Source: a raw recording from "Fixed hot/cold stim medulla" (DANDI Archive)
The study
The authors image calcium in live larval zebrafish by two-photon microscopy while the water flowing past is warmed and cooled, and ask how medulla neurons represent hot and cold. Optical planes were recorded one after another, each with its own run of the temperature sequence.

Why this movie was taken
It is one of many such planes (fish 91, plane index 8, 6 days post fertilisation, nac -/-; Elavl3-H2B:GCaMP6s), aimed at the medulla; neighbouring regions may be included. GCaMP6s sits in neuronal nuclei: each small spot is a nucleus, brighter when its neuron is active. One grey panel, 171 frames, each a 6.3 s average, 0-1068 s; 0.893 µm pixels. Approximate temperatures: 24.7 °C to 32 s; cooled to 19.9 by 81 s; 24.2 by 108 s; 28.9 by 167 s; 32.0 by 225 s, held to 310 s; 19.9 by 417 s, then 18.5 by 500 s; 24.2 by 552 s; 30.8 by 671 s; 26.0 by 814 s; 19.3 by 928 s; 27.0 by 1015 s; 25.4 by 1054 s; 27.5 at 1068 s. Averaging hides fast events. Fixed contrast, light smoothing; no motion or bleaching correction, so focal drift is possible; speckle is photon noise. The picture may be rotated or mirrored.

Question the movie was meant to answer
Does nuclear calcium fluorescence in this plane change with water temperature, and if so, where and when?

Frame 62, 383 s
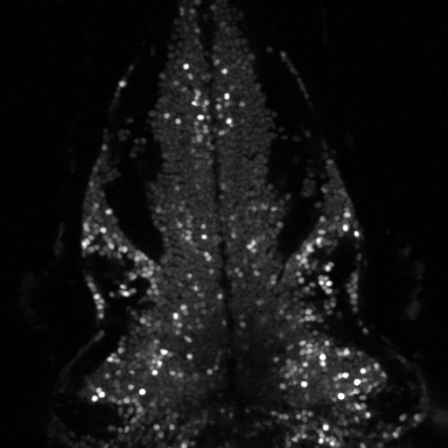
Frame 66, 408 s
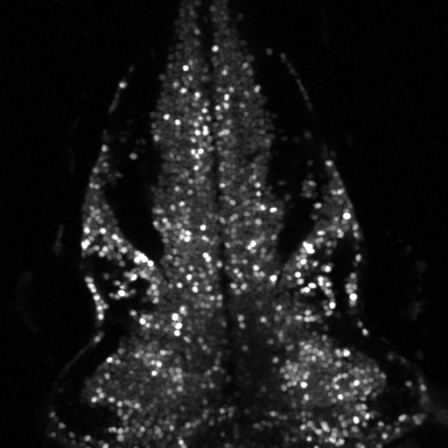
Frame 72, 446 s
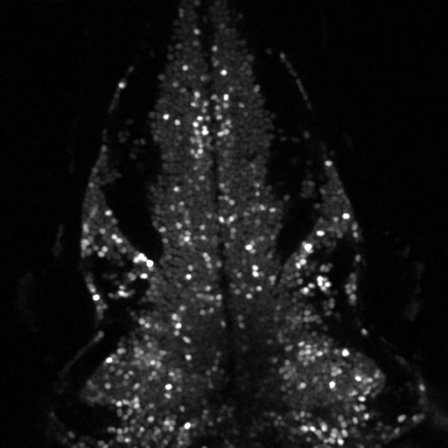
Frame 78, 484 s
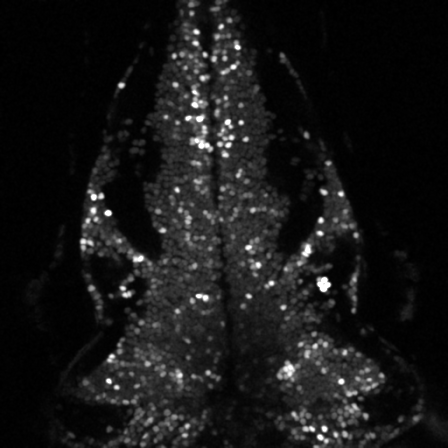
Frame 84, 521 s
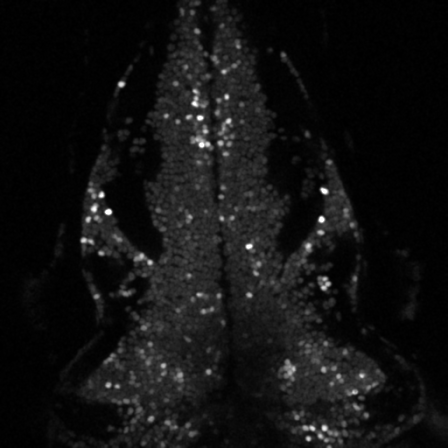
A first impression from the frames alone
Same temperature, opposite activity: near 21 °C neurons are recruited during cooling but fall quiet during warming. Frames: near 21 °C in the second cooling (408 s) many neurons on both sides are bright, but near 21 °C during rewarming (521 s) most have dimmed. Dimming begins at 509-521 s while the water is still colder than or equal to the recruiting temperature. The third cycle repeats this, with cells lit at 911-974 s and dimming by 980 s at 19-20 °C. Established: nuclear GCaMP6s lags firing by seconds, so a lag should prolong brightness and not cut it short. Inference: the cold-driven population carries direction of change as well as level, through a derivative input, warming-driven inhibition or adaptation.

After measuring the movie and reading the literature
Cold-driven hindbrain neurons depend on thermal history
In two zebrafish larvae, about seven in ten hindbrain nuclei that respond to cold were brighter at 21 °C while water was cooling than while it was rewarming after a long cold spell, and many of them (44% had at least halved) faded before any rewarming began.

What could not be tested comes first: there is no longer hold without warming, no varied warming rate and no tail recording, so the mechanism is open. A model test meant to separate adaptation from a rate signal gave a split result.

The observation is largely there. To avoid choosing cells on the cycle in question, I detected nuclei on the first cold episode and kept those whose surroundings match between limbs. At 21 °C, 673 of 941 nuclei (72%) in five planes of two fish are brighter on cooling than on rewarming in the second cycle, and 658 (70%) in the third. In the main movie this is 140 and 143 of 200. The third cycle therefore does repeat at the level of cells, though mean brightness goes the other way in one plane. My first version said it did not; that came from a biased cell set.

The first cycle, with no cold hold, is the least clear. At 21 °C it is even (469 of 941), but only seconds after the turn, when indicator lag matters. Twenty seconds into warming, 529 (56%) are brighter on cooling, against 669 and 602 in the later cycles. Three planes show a loop in the mean and two show the reverse. I withdraw the claim that the loop is absent without a hold.

The reader's timing needs correcting. By the end of the second cold hold, before any warming, 415 of 941 nuclei (44%) had at least halved, while 255 (27%) had risen by half or more. Nuclei classed as fading on the third cycle alone, 364 of 941, fade in the second hold in every plane, in the main movie from 7.0 to 2.2. So phasic decay in steady cold is real and reproducible, most simply adaptation. It is not the whole story: in the main movie only 46% of the mean fall comes before warming, and 79% of nuclei fall further once warming starts. Loss of cold drive explains that, but inhibition by warming would look alike.

Processing: each frame averages 15 raw frames (6.3 s), which blurs timing by seconds but cannot make a decay lasting over a minute. Smoothing and fixed contrast clip at most 0.3% of pixels. The whole recording was used. No motion correction was applied and the plane shifts above about 23 °C, so later dimming cannot be read cell by cell; a mismatch between logged and true temperature could enlarge the loop.

The nearest paper I opened reports cooling responses that fade at stable cold in mouse lamina I neurons. What remains new is the zebrafish medulla case. No source paper was available to check.

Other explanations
1. Warming-driven suppression, or an explicit direction signal. For: 745 of 941 fall on warming; faster decay in warming; a loop remains in cycle 1 without a hold in 3 of 5 planes. Against: falling cold level predicts the same; 44% had halved before warming; cycle 1 is reversed in 2 of 5 planes. Not excluded: contributor 40%, main cause 15%.
2. Level plus rate of change (derivative). For: wins out of sample in the main movie and plane 9. Against: loses in 3 of 5 planes. Not separable from a fast adaptation: 25% as main description. It also makes brightness differ by direction, so the reader's 'derivative input' stays open.
3. Level code with indicator lag only. Against: out-of-sample R2 0.21 to 0.43 on the training cycle, and lag predicts brighter warming, opposite to cycle 2. But on the test cycles it beats derivative in 2 of 5 and adaptation in 2 of 5 planes. 3%.
4. Focal shift. For: plane changes above about 23 °C. Against: texture-matched nuclei, stable hold, some nuclei rise as others fall. Main cause 5%.
5. Fish temperature differs from log. For: image drift suggests up to about 2 °C offset between limbs, enough to enlarge the loop. Against: cannot cause fading while logged water still cools. Contributor possible.
6. Motor state or arousal: no tail record, cannot tell.

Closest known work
Nearest: PMC8374708 (opened): mouse lamina I projection neurons; cooling responses decline at stable cold held more than a few seconds. Same: central cold cells fade during steady cold. Differs: mouse spinal cord, seconds not tens of seconds. What is left as new: only the case, larval zebrafish medulla, with slow ramps.
PMC10572325 (opened): Drosophila larva cold nociceptors peak with rate of fall, then spike tonically with adaptation; model neurons silent on the way back. Peripheral, fly.
PMC10624821 (opened): Drosophila second-order neurons, adapting ON cells for either direction and non-adapting thermometer cells. Fly, bidirectional.
PMC4843090 (opened): review; insect cold receptors excited by cooling, inhibited by warming, precedent for rival 1.
From memory, not opened: mammalian cold fibres overshoot on cooling and pause on warming; zebrafish heat-evoked hindbrain work (Haesemeyer group).

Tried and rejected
Nuclei detected on the cycle-2 maximum: biased towards cells bright then; gave a reversed or absent cycle-1 loop in main and a 73-97% pre-warming share; replaced by cycle-1 detection, which in turn may favour cycle 1. In-sample model ranking: failed out of sample in 2 of 5 planes. Start-temperature effect and late-group dip: failed the independent count. Cycle-2 warming decay constants 24-173 s: too variable to use. Fish 76: registration correlation 0.15-0.43 in cycles 1 and 3, excluded. Median cell in plane 2 did not fade before warming in the older set (ratio 1.14; main 0.68).

